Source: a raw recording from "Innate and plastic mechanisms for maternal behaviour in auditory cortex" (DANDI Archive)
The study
The authors image calcium in excitatory or inhibitory neurons of the auditory cortex of female mice while playing pure tones, recorded pup distress calls, and calls morphed to be faster or slower. They ask how much of the cortical sensitivity to pup calls is innate, and how experience with pups and oxytocin shape it.

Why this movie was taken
It is one of many recordings. This pup-naive virgin female (C57BL/6) was never co-housed with a mother and litter; she is a control for hearing calls under the microscope on three consecutive days, and this is day 1. The file label lists one non-prototypical call (j1a) and two prototypical calls (j5b, j6b); prototypical calls have the most common interval between syllables. Sound times are not stored. One grey panel shows in vivo two-photon imaging of a calcium indicator (name not recorded) in excitatory neurons; a cell brightens as calcium rises with firing. Frames are about 0.26 s apart, 0 to 58.11 s, an excerpt from raw frames 875-1108 of 1220. A 7-frame (1.8 s) running mean and light smoothing blur fast events; flickering grain is photon noise. Motion and bleaching are uncorrected, contrast is fixed, the scale is unknown, and the view may be rotated or mirrored.

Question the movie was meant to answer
Do excitatory neurons in a pup-naive female change in brightness while prototypical and non-prototypical calls are played, and if so which cells and when?

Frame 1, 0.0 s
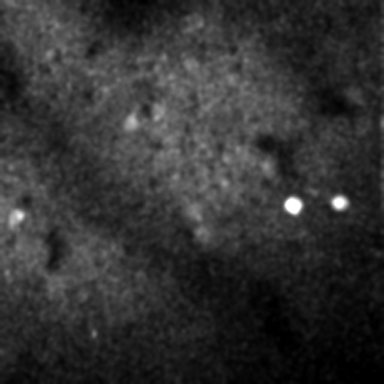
This is a patch of living auditory cortex, where excitatory neurons carry a calcium indicator. In such neurons, sound-driven input from thalamus and other cortical cells triggers spikes, voltage-gated channels admit calcium, and the indicator brightens, then fades over roughly a second as pumps clear the ion. In other auditory cortex recordings, firing is sparse, with each sound driving only a few cells strongly. The experiment asks whether this virgin's circuit, without pup experience, already responds to distress calls, and whether prototypical syllable timing matters.

At this moment most of the population appears quiet. A diffuse glow, mostly from neuropil (intermingled dendrites and axons), fills the tissue, and most somata barely rise above it. The elongated dark gaps are probably blood vessels or their shadows, and the small dark spots may be unlabelled cells or indicator-free nuclei. A few cell bodies are moderately bright, including one beside a small dark spot in the brighter neuropil and one at the tissue's edge of view. Two neighbouring round somata far outshine the rest, one of them saturated. They could be firing strongly, but heavy indicator expression or poor health with chronically high calcium would look the same; only a rise or decay over time can separate these.

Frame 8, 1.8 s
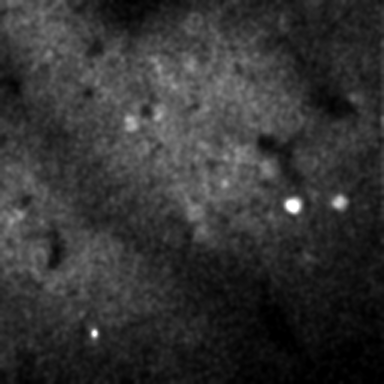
Calcium is probably being cleared from two somata that had fired earlier. The dimmer of the bright pair fades steadily over 1.8 s, and the cell at the tissue's edge sinks most of the way into the neuropil. The pace suits ion extrusion and unbinding from the indicator after a burst, which argues against fixed, chronically high calcium in that dimmer neuron. Its partner stays saturated, so modest changes there would be hidden.

Meanwhile, a small, compact structure far from the pair brightens from barely visible to intense within about 1.5 s, no slower than the averaging window would make an abrupt jump. It is about half as wide as the somata, so it may be a dendrite crossing the plane or the cap of a cell mostly out of focus. Calcium entry is the likely cause.

The fixed pattern of gaps and inactive cell bodies barely changes, so a focal shift is not needed to explain these opposite changes. The neuropil gains only about 3%, giving no clear sign of a population-wide sound response.

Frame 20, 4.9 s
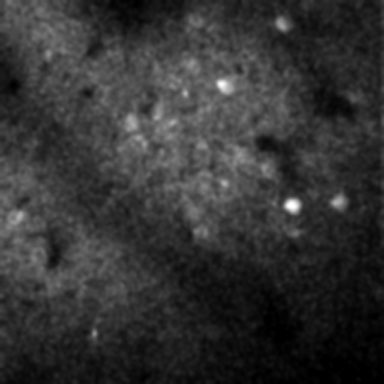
Two more excitatory neurons have probably fired and loaded with calcium, one after the other. The soma near a vessel-like gap at the margin of the brighter neuropil starts to rise by about 2.3 s and then holds. The second, within that neuropil, jumps from near background at 3.3 s to bright by 3.8 s and is still bright at 4.9 s. Its neighbours do not brighten with it, so a focal shift alone is an unlikely cause, although the fine tissue texture does change somewhat. The bright spot on one side of this soma may be a process or a second cell overlapping it.

The small compact structure fades over the same 3 s, as expected if calcium is being cleared after a brief event. The formerly saturated soma also dims, which weakens the idea of fixed, chronically high calcium there.

Onsets more than a second apart and flat neuropil suggest sparse, unsynchronised firing. Without sound times, call-evoked and spontaneous activity cannot be told apart.

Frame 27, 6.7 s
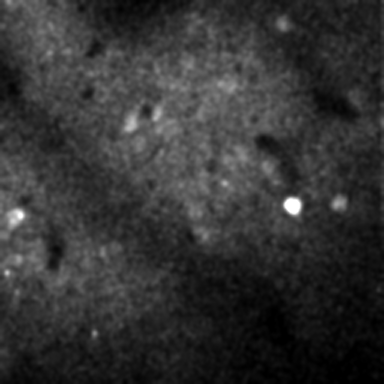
The neuron that had jumped to bright within the neuropil now clears its calcium. It peaks at about 5.1 s, loses half its added signal in roughly 0.8 s and is a faint patch by 6.1 s. That is a short event, its length partly set by the averaging window, and the surrounding pattern of gaps and inactive somata stays put, so a brief burst is the likely cause. A soma just beside one of the two cells flanking the dark spot also lights for about a second, around 5–6 s.

The saturated neuron brightens again from about 4.9 s, which suits renewed calcium entry, while its dimmer neighbour does not follow. From 6.1 s the neuron at the tissue's edge, which had faded at the start, rises sharply again, and a small spot close to it begins to rise at the same moment; shared input or a process of the same cell could explain the match.

The neuropil lifts by about 6% between 4.1 and 5.9 s. A rise that faint could be weak summed activity, but it is too small to call a population response.

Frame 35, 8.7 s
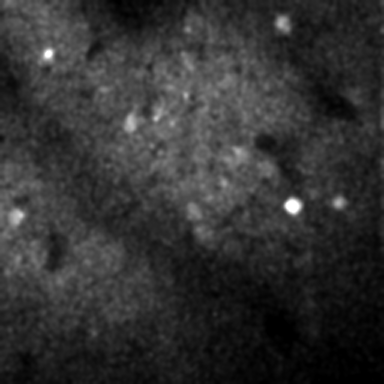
A second excitatory neuron, separate from the small spot that lit near 1.8 s and lying on the far side of the tissue from it, probably fires a burst and loads with calcium. It starts rising by 6.9 s, is bright by 7.4 s and then holds. It is wider than that spot but narrower than the round somata, so it may be a cell cut near its cap. Its rise is no slower than the averaging window, and the tissue around it keeps its pattern, so firing explains it better than a change of depth. The earlier spot keeps fading over the same seconds.

The neuron at the tissue's edge saturates at about 6.7–8.2 s and then loses half its added signal within roughly 1.3 s, as expected when calcium is cleared after a burst. A small spot beside it peaks with it at 7.7 s and fades too. The soma beyond the brighter neuropil, which had begun firing near 2.3 s, gains signal again. The saturated neuron and its neighbour change little. Neuropil drifts back to its mean, so there is still no sign of a population-wide call response.

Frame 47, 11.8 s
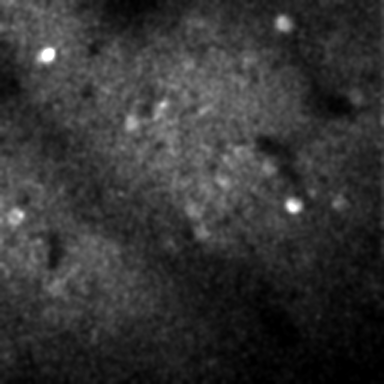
The neuron that lit at 7 s probably fires a second, stronger burst. It dims slightly until 9.7 s, then brightens from about 10 s and spreads from a compact core to a saturated, soma-sized disc by 11.8 s. Calcium filling the whole cell body, with some of it slightly out of focus, would look like this, and saturation exaggerates the width. The rise is too abrupt for slow drift, and the pattern of gaps and inactive cells around it does not change across the step.

Other cells follow their own courses. The soma beyond the brighter neuropil peaks near 10.5 s and starts to decay. The tip of a process beside one of the two somata flanking the dark spot flares briefly, peaking at 11.5 s. The edge neuron has a smaller second rise to 11.8 s and shows a brighter rim around a darker centre, as expected if the nucleus excludes the indicator. The dimmer neuron of the bright pair fades gradually from 8.7 s, while its partner falls slightly, probably by calcium clearance. Neuropil gains only about 3%, so no broad call response is evident.

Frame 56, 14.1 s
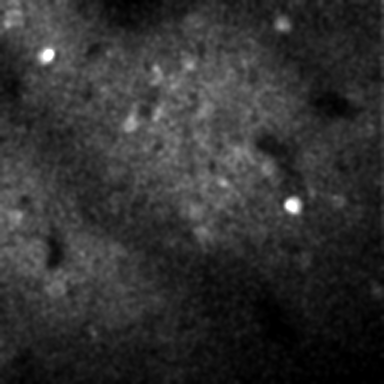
A few more neurons probably take up calcium one after another while others clear theirs. At about 12.8–14.1 s a ring-shaped soma lights at the tissue's corner, the ring suggesting cytoplasmic indicator around a nucleus that excludes it. It appears in place, within the time the averaging window gives to an abrupt jump. A patch within the brighter neuropil, beside one of the two somata flanking the dark spot, rises by 13.8 s, and a faint ring-like cell below a vessel-like gap had its own brief event near 12.8 s.

The brighter neuron of the original pair has just dipped below the display ceiling when it rises again from about 13 s and saturates, which suits renewed firing; its partner stays faint. The edge neuron and the soma beyond the neuropil go on fading, as calcium clearance would produce. The soma that became disc-like by 11.8 s remains saturated.

The pattern of gaps, dark spots and inactive somata changes no more here than in quiet stretches, so a moving plane is not the main cause. Neuropil falls a few per cent, the opposite of a broad response.

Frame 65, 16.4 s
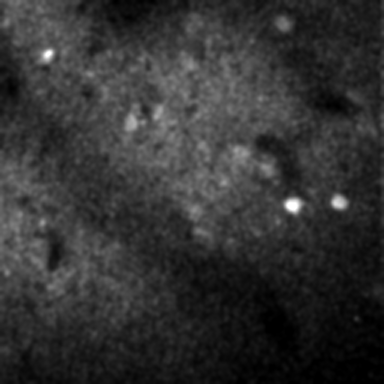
The dimmer neuron of the original bright pair fires and takes up a large calcium load. It is near background until 14.8 s, shows as a faint full-sized soma by 15.4 s and is bright by 16.4 s, with half of the rise reached at about 15.9 s. A steady gain at nearly constant width is what calcium filling a cell body looks like, and the running mean stretches an abrupt onset into this ramp. Its partner stays bright without a matching jump, so the two neighbours are not being driven as one.

A faint process-like streak beside this soma, visible at 14.1–14.8 s, is lost as the soma lights; it may have been a dendrite or axon that was briefly active. The corner soma and the neuropil patch fade, and the neuron that had been disc-like since 11.8 s shrinks toward its compact core, all consistent with calcium clearance after firing. Neuropil recovers about 3% by 16.4 s, too little to count as a broad call response.

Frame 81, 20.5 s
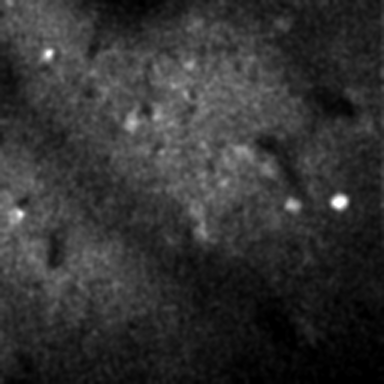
The two bright neighbouring neurons swap rank because their calcium levels diverge. The formerly dimmer neuron saturates by 16.6–17.2 s and stays there, while its partner begins fading around 17 s and is only moderately bright by 20.5 s. That fade outlasts the 1.8 s averaging window and is smooth, as expected when firing stops and calcium is pumped out. The two cells keep their places and widths, so independent firing explains the swap better than a sliding plane.

The compact neuron that was disc-like earlier has another, smaller burst: it stops fading, rises from about 18.2 s and peaks near 19.7 s. Small bright points, possibly cut dendrites, light in the neuropil by 17.2–17.7 s and mostly fade by 19.2 s. The soma beyond the neuropil decays almost to background. By 20.5 s the edge neuron climbs steeply from near background, its third rise.

Neuropil is up about 4% at 17–18 s and then falls back. That may be weak summed activity, but it does not coincide with a general lighting of somata.

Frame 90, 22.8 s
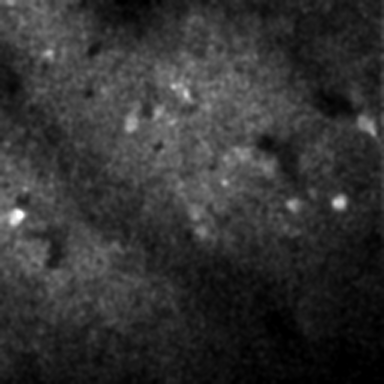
A neuron next to the far vessel-like gap fires and loads with calcium. It is barely above neuropil until 21.5 s, emerges at 22.0 s and is bright by 22.5 s, with a tapering extension that is probably the base of a dendrite. Calcium entering the soma and proximal dendrite together would look like this, and most inactive structures in the field keep their brightness and place, so a depth change is a weaker explanation.

The edge neuron keeps gaining signal and saturates from about 21.2 s. In contrast, the saturated member of the original pair dims gradually from about 21 s, and the compact neuron fades to a faint spot, both as calcium clearance would produce. Two adjoining bright points in the neuropil light in turn, one peaking at 21.8 s and the other at 22.8 s; they are much smaller than somata and are probably processes carrying brief calcium events.

These rises are spread over more than two seconds. Neuropil stays level, so again no broad call response is evident.

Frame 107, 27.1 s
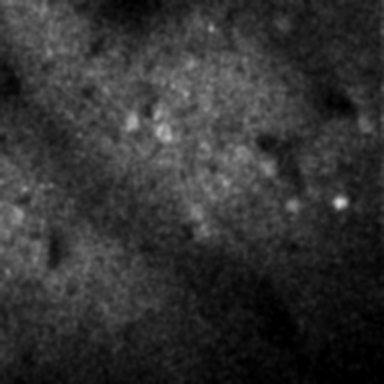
Two neurons that fired earlier are clearing calcium. The edge neuron that had saturated holds until about 24.3 s, then fades over roughly 2.5 s almost into the neuropil; this outlasts the averaging window, as a decay after sustained firing should. The tapering neuron by the far vessel-like gap peaks at about 23.6 s and loses half its added signal in under 2 s, with soma and extension fading together.

New activity is scattered. A small spot near the edge neuron, in the place that flashed around 7.7 s, rises at about 24.1 s, peaks at 25.3 s and is nearly gone by 26.4 s. Its return to the same place suits a repeatedly active process or cell cap. This time it starts as the edge neuron is about to decline, so the two are not always driven together. The brighter neuron of the pair recovers from about 23.6 s, a small further burst. A soma in the neuropil emerges at 26.4 s and by 27.1 s has a brighter rim, as expected if its nucleus excludes the indicator.

Neuropil stays within about 2% of its mean, so no broad response is evident.

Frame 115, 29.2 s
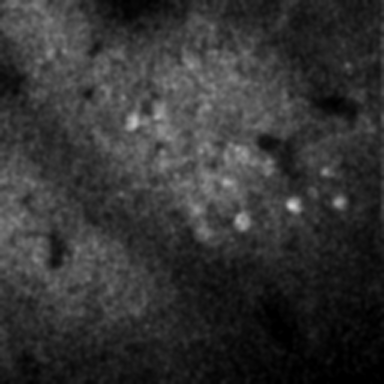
Two excitatory neurons and a nearby small structure take up calcium almost together. A round soma at the lower margin of the brighter neuropil is absent until 28.2 s, shows faintly at full size by 28.4 s and is bright by 28.9 s. The dimmer of the two bright neighbours strengthens over the same second, and a small spot on the other side of the pair appears with them; half-rises fall within about 0.3 s of each other. The pair's other neuron dims by 27.9 s and then holds. Closely timed rises in several cells could reflect shared input, perhaps a sound, but one coincidence may also be chance.

The rimmed soma that emerged at 26.4 s peaks near 27.9 s and loses half its added signal in about a second, a short event with clearance.

Neuropil lifts by about 5% from 28.0 s in several regions at once. That faint rise coincides with the cluster, so this is one of the better candidates so far for a shared, weak response, though a small sideways tissue movement begins around the same time.

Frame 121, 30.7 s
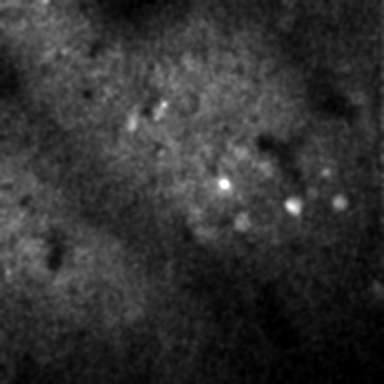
A compact structure in the brighter neuropil takes up calcium sharply. It rises from a faint patch at 29.4 s to a bright spot by 30.0 s, then saturates and holds. At moderate brightness it is about two-thirds as wide as the round somata, so it is probably a cell body cut off-centre or a thick dendrite. Strong local calcium entry would suit the lack of brightening around it beyond a thin halo, which is probably blur.

The process beside the dark spot becomes a streak with a bright tip, reaching half of its rise at the same time, 30.0 s. The tip flared once before, near 11.5 s, without this structure, so they need not share a source.

The round soma that brightened by 28.9 s fades from about 29.7 s with a half-decay of about 1.3 s, while the dimmer neighbour peaks near 30.5 s and then falls more slowly. Different decays after a common start would follow from different spike numbers in the two cells. The tissue slides slightly sideways here, but far less than a soma's width, which cannot produce such large changes. Neuropil loses the small gain it made before 29.4 s.

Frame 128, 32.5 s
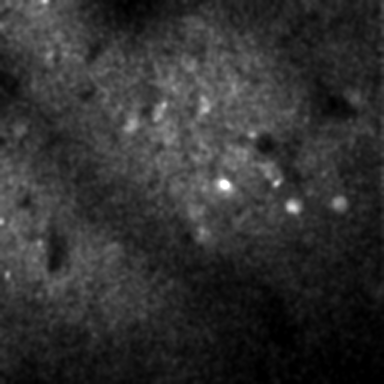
Two small points flanking the elongated vessel-like gap light up together, which suggests that they belong to one neuron or share input. Both start near 31.2 s and reach half of their rise at about 31.7 s, the one at the gap's lower end far stronger than the other. They are about half as wide as somata, so they are probably cut processes into which calcium is entering. A patch in the brighter neuropil follows from about 32.0 s and is clearly up by 32.5 s, as the start of another calcium rise would look.

A real but small tissue movement overlaps these events: the field slides by about a sixth of a soma's width between 29 and 32.3 s, and the gap shortens to a rounder dark spot, so a slight depth change may affect the finest structures. It is too small to account for cells lighting from background.

The round soma at the lower neuropil margin completes its fade by about 32.0 s. The compact structure in the neuropil stays saturated beyond the averaging window, so sustained calcium in one cell fits better than a brief event. Neuropil falls slightly.

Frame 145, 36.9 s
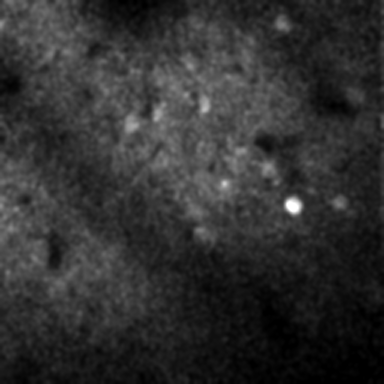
One neuron in the brighter neuropil gives a textbook calcium time course. The patch that emerged at 32.3 s brightens to a peak around 33.8 s, then fades slowly through 36.9 s while staying in place, losing half its added signal in about 2.8 s, as expected if a burst admits calcium quickly and pumps clear it more slowly. The two points beside the vessel-like gap peak together at 33.0 s and fade over 1–2 s.

The compact structure fades from about 33 s, loses its saturated core by 34.8 s and is a faint spot by 36.1 s. This is longer than the averaging window and suits clearance after sustained firing.

The pair behave independently again. One neuron has a small rise to 33.8 s and then declines, while the other jumps to saturation, half-risen at 35.6 s, as its neighbour dims. The soma beyond the brighter neuropil, active in the first quarter of the movie, begins to light again by about 36 s. The tissue is returning slowly to its earlier position without any step at these onsets, so firing is the likely cause. Neuropil stays level or slightly low.

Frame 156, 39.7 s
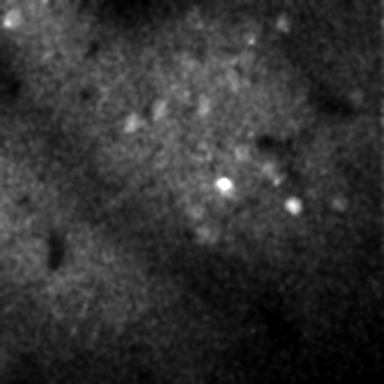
The compact structure in the brighter neuropil takes up calcium again. It stays a faint spot until 38.4 s, strengthens at 38.7 s, then brightens sharply by 39.2 s and is saturated at 39.7 s, about 9 s after its previous rise. A repeat in exactly the same place, with the tissue now steady, suits a second burst in one cell.

Other cells start earlier. A soma at the tissue's corner, where the ring-shaped one lit near 13.8 s, emerges from about 37.4 s, peaks at 38.9 s and is already falling by 39.7 s; its dimmer centre suits a nucleus excluding indicator. The tip of the process beside the dark spot flares to 38.4 s and fades. The two points flanking the vessel-like gap begin to rise together again from about 38.9 s, which strengthens the case that they belong to one cell or share input.

The brightest neuron of the pair declines gradually, consistent with calcium clearance. The onsets run over about two seconds rather than together, and neuropil stays within about 2% of its mean, so no broad call response is evident.

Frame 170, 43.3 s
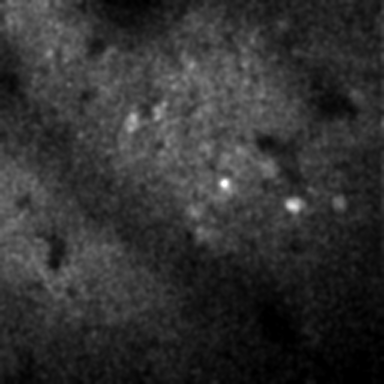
Several neurons clear calcium after firing, each at its own pace. The corner soma and a patch in the brighter neuropil fade almost to background by 41.0 s, while the soma beyond the neuropil takes until about 42–43 s. The compact structure peaks near 40.4 s, then its saturated core shrinks through 43.3 s, longer than the averaging window. The two points beside the vessel-like gap peak together at about 40 s and fade together. Different durations in cells that all stay in place suit different amounts of firing better than loss of a common plane.

There is new activity too. The small spot near the edge neuron, seen at 7.7 and 25.3 s, flashes again, peaking at 41.0 s, and the edge neuron has its first visible rise since about 27 s, a weak one peaking near 41.5 s.

The brightest neuron of the pair fades slowly and looks broader by 42.8–43.3 s, perhaps with an adjoining process included, while its dim partner starts to strengthen. Small changes in the gaps and dark spots leave room for slight movement. Neuropil peaks only about 1% above its mean, so no broad response is evident.

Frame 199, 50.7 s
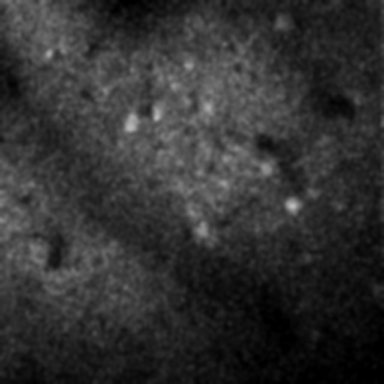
The compact cell or process gets one more boost of calcium and then clears it. It brightens again from about 43.5 s and peaks around 44.5–45 s, loses its saturated core after 46 s and nearly merges with the neuropil by 50.7 s. A quick rise and a decay of about 5 s, far longer than the averaging window, suit a burst followed by extrusion. The regrowth also means the shrinkage up to 43.3 s was not one smooth clearance.

An angular patch in the neuropil, in the place that fired near 33 s, peaks at 45.3 s and falls by half within a second, and the dim partner of the bright pair rises until about 46 s. Shared input could drive all three, but the pair's brighter neuron is dimming meanwhile, as clearance would make it.

Later, activity passes to other cells. The partner fades almost completely, the soma beyond the neuropil relights to 48.4 s, the edge neuron shows a weak rise near 49 s, and a soma at the neuropil's lower margin peaks at 50.2 s. This staggered turnover suits sparse firing. Neuropil is up 2–3% at 50 s, so no broad response is evident.

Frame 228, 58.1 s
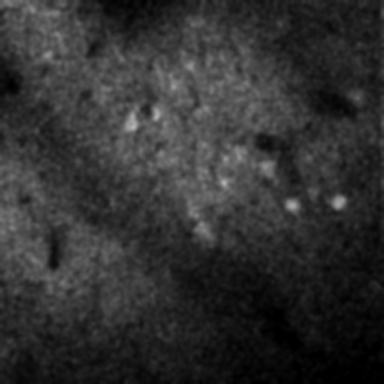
The two bright neighbouring neurons take up and then clear calcium, one slightly after the other. The brighter one rises from about 51 s, touches saturation at 52.5–53 s and then declines through 58.1 s, a fast rise and slow fall that suits a burst followed by extrusion. Its partner is half-risen at 52.7 s, about 1.2 s later, peaks at 54.0 s and weakens by 55.6–56.8 s, then climbs again from about 57 s to overtake it slightly at 58.1 s. The early rises could reflect shared input, but the final rank swap shows that the two also fire independently.

A thin arched process between the pair, reaching toward the partner, shows at about 56–57 s and is lost by 58.1 s; it may be a briefly active dendrite or axon. A bright point in the neuropil, the one that lit at 21.8 s, flashes again and peaks at 56.6 s. The soma beyond the neuropil fades, and the compact structure has merged with the neuropil by 52.0 s. A vessel-like gap narrows to a slit, so slight movement or a small change in vessel width is possible.

Neuropil varies by no more than about 2% here. The interval thus shows staggered changes in a few cells, without a broad population response, and cannot link any of them to a call.

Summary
In auditory cortex, synaptic input drives excitatory neurons to spike. Calcium then enters through voltage-gated channels, the indicator brightens, and pumps restore baseline. Here a few cells did this strongly at different times while most stayed quiet. Both neighbouring neurons were bright at 0 s, then exchanged dominance: one led at 11.8 and 36.9 s, the other at 22.8 s, and both were moderate at 58.1 s. Other cells fired in episodes: an edge neuron (7.7 and about 21–25 s), a compact, later disc-like neuron (7–20 s), a tapering neuron (23.6 s), a round soma (29.7 s), a compact neuropil structure (30.0, 39.2 and 44.5 s) and a corner soma (38.9 s).

Most of these are probably calcium transients rather than changes of depth. They rise about as fast as the running mean allows, mostly fall to half over about 1–5 s, and recur in the same places, each cell on its own schedule. Meanwhile the pattern of vessel-like gaps and inactive cells persists from start to end, and the two somata beside a dark spot vary by only about 6%. The field slides by at most about a sixth of a soma's width, mainly at 28–33 s, so small depth shifts remain possible for the finest structures. In another recording of this field on the same day, many of the same cells sit in the same places but light at other times.

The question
The movie answers partly. Excitatory neurons in this pup-naive female do change in brightness, and the cells and times can be listed, as above. Activity is sparse and staggered, as in awake rat auditory cortex, where sounds drive under 5% of neurons strongly at any instant (PMC2214813). Onsets are not clustered beyond chance. Neuropil wanders by only about 5%, with its fastest lifts near 5, 16 and 29 s; the last coincides with three closely timed cell onsets and is one candidate for shared drive. In the other same-day recording neuropil rose by up to about 10%, so a rise of that size would have been seen here. Brief or weak responses could still be hidden by the running mean. Without sound times, spontaneous and call-evoked activity cannot be separated, nor prototypical from non-prototypical calls. One recording also cannot show what is innate.

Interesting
1. Two adjacent neurons repeatedly exchange dominance (11.8, 22.8, 36.9 s). Their rises are not coupled here or in the other same-day recording, although one followed the other by about 1.2 s near 52 s. They may receive different inputs or have different tuning. Confidence is high for the separate signals, moderate that firing causes them and low for tuning. Motion-corrected traces from repeated, timed tones and calls would test this, with a calcium-independent second marker to control for depth.

2. Two small points flanking a vessel-like gap brighten together at about 33 and 40 s, and do so again, twice, in the other same-day recording. They are probably sections of one neuron's processes; in layer 5 visual cortex neurons, calcium transients are highly correlated across the apical tuft (PMC6974354). Confidence is high for the joint activity and moderate for a single cell. A z-stack with sparse labelling would show whether they connect.

3. The compact structure rises at about 30.0, 39.2 and 44.5 s in the same place. It is about two-thirds of a soma's width and may be a cell body cut off-centre. The unequal gaps, about 9 and 5 s, argue against a response to every sound at a fixed interval. Confidence is high for recurrence and low for sound-locking. Aligning its rises to sound times, with silent trials, would test locking.

